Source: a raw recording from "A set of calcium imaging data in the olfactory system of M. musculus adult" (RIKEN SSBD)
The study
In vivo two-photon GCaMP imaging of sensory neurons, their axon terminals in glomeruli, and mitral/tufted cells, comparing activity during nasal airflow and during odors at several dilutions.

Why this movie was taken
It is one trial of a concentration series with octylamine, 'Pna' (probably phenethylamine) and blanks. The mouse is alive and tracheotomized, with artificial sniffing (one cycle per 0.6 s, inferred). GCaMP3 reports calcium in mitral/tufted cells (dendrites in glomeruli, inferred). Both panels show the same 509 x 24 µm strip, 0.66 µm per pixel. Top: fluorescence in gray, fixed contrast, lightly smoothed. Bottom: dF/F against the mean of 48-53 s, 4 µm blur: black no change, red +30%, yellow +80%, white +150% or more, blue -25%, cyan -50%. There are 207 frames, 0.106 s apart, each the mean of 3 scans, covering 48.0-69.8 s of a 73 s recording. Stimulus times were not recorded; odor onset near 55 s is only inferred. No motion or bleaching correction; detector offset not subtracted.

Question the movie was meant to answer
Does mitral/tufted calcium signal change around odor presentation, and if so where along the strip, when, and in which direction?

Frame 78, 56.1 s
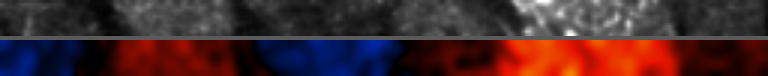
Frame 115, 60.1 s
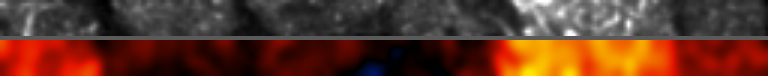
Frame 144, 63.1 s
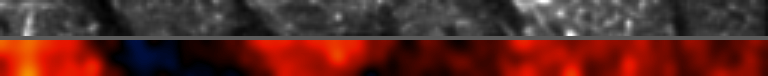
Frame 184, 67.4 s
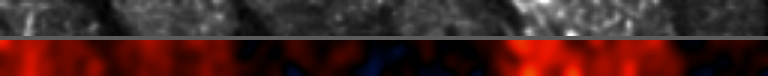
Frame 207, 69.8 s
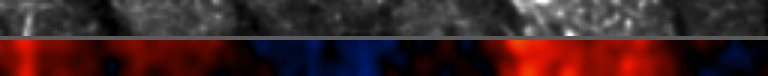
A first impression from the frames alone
Weak or suppressed tufts surge together before the strongly driven glomerulus loses its drive. Seen: after about ten sniffs of suppressed or modest signal, the third, end, fourth and far-end tufts jump within one sniff at 61.1-61.3 s and peak near 61.9 s (notes: +45, +49, +27, +36%). The brightest still cycles at full height and falls only from about 62.4 s, while the second sinks to its lowest floor. The surge comes about 6.0 s, or ten sniff periods, after the 55.1 s onset. Known: juxtaglomerular and granule interneurons can laterally inhibit mitral/tufted cells. Inference: falling octylamine may release inhibited or receptor-antagonised glomeruli before a more sensitive glomerulus loses its input, so these would be concentration-threshold off-responses rather than ordinary rebound. An airflow transient at valve closure is the main alternative.

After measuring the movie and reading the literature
Weak glomeruli flare up as an odor ends
In one octylamine trial, about six seconds after the odor response began, four of six glomeruli in a mouse olfactory bulb brightened together two sniffs before the most strongly driven one faded; this full pattern was seen in only one of four odor trials, and that the odor was ending is inferred.

Whether the odor ends here, and why these glomeruli rise, cannot be tested in these files: no stimulus trace exists, duration never varied, and sensory axons were not imaged. What can be tested is the event.

It is real. About ten sniffs into octylamine 1:300, third, near-end, fourth and far-end glomeruli (4 of 6) step up in one sniff, by 4.0 to 8.8 times their usual sniff-to-sniff variation. The third climbs 15 points more in the next sniff. The brightest falls only two sniffs later, and the second sinks to -17%. The gray panel shows the same steps in both halves of each glomerulus, so the colour map and blur did not produce them. Signs are opposite in neighbours and there is no image shift. Two of the four were already modestly excited, so 'suppressed' is too strong.

The full pattern occurs in 1 of 4 odor trials. At 1:900 only the near-end glomerulus passes 4 SD before the brightest falls, after a dip, and fourth and far-end glomeruli do not rise. With Pna, 2 of 2 trials have late surges, but the brightest falls in the same sniff. Counted loosely, 4 of 4 odor trials show some glomerulus rising near the end of the response, against none above 4 SD in one blank. The blank is imperfect: it drives two glomeruli for six seconds, and its near-end glomerulus makes a small step (3.5 SD) timed as in three odor trials. Flow or valve effects may contribute there.

An OFF response is the likeliest reading, since the surge follows a varying onset by about 6.2 s, near the time the blank and Pna responses collapse. The concentration-threshold idea is weaker. In its favour, third, fourth and far-end glomeruli sit lower at 1:300 than at 1:900. Against it, the near-end glomerulus rises with dose, the third gives no flash at onset, and its surge overshoots its 1:900 level. I first thought the brightest outlasted the odor longer at the higher dose; with onset-aligned windows the difference is 0.37 s or less, under one sniff. Release from inhibition, adaptation and antagonism remain unseparated.

The nearest paper I opened, PMC13066794, already reports inverted OFF patterns and rebound in mouse mitral/tufted glomeruli. PMC11908152 reports non-monotonic dose curves, and PMC3578271 OFF glomeruli and rebound in juxtaglomerular cells. What remains is the order, weak glomeruli before the strong one fades, as a four-glomerulus event in one trial. The source paper could not be read and may plot it.

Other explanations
1. Ordinary rebound or lateral disinhibition at odor offset without a concentration threshold (about 40%, within the best explanation). For: g2 and g3 in Pna 1:300 go from -4 and -8% to +17 and +7% as g5 collapses. Against: in octylamine the rise precedes the g5 fall (2 of 4 odor trials), and g1 and far end were not suppressed. A source of inhibition other than g5, outside the strip, could reconcile this; untested.

2. Airflow or valve transient at closure (about 20% as main cause; about 50% as contributor in g1). For: g1's smoothed peak is at onset +6.29 to 6.33 s in three odor trials and the blank alike, and blank g1 steps +7 points (3.5 SD). Against: 0 of 3 of g3, g4 and far end rise in the blank. The blank is not clean: it evokes six seconds of signal in g4 and g5 (up to 40%), so it may reflect flow, solvent or contamination.

3. Delayed circuit response fixed about 6 s from onset (about 10-15%). Not testable, because duration was never varied. Against: g4 and g5 in the blank, and g5 with Pna, end at nearly the same time.

4. Receptor antagonism lifted as ligand falls (about 10%, a form of the concentration version). No sensory-axon data.

5. Motion, focus, display, blur or splice artefact (under 3%): checks.

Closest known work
Nearest: PMC13066794 (opened). Mouse mitral/tufted glomerular dendrites, 5 s odors; OFF patterns anticorrelated with ON patterns, with rebound of suppressed glomeruli. Same structure and same kind of event. It is trial-averaged at one concentration and says concentration scaling remains to be tested; in the passages I read it does not describe weak glomeruli rising before a strong one falls. What is left as new is that ordering, seen as a four-glomerulus event in one trial.

PMC11908152 (opened): nearly half of mitral/tufted glomeruli have increasing-then-decreasing concentration curves, explained by intra- and interglomerular inhibition. Offers a mechanism; no offset event in the passages read.

PMC3578271 (opened): OFF responses in juxtaglomerular cells and 2% of responding glomerular regions, following odor duration; post-inhibitory rebound in 4 of 7 cells; ON-to-INHIBITED switches at higher concentration. Different cells, no ordering between glomeruli.

PMC7335155 (opened): receptor antagonism in mixtures in sensory neurons; no offset result in the passages read.

PMC8059884 (opened): glutamate onto mitral/tufted cells can return slowly after odor offset; relevant to g5 outlasting.

PMC5890244 (opened): concentration-dependent excitation and inhibition of sister cells; first sniff only.

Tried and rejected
Lateral motion, splice, saturation, global brightness and colour-map decoding: rejected. Later loss of g5 at the higher octylamine dose: my first measure used windows unequal relative to onset; the aligned one leaves less than one sniff, so it is withdrawn as support. One non-monotonic curve for all glomeruli: rejected for g1. 'Before the strong glomerulus fades' as a general rule: rejected, 2 of 4 odor trials only. Blank as a clean negative: rejected, because it responds. Change in sniff rhythm: fits show no common phase jump, with g2, g5 and g3, g4 shifting in opposite directions, but fits during changing signal are too uncertain to build on. Anticorrelation of steady level and offset change across glomeruli (r -0.38 to -0.99, n = 6): not used, as the blank shows it too and any return to baseline gives it.

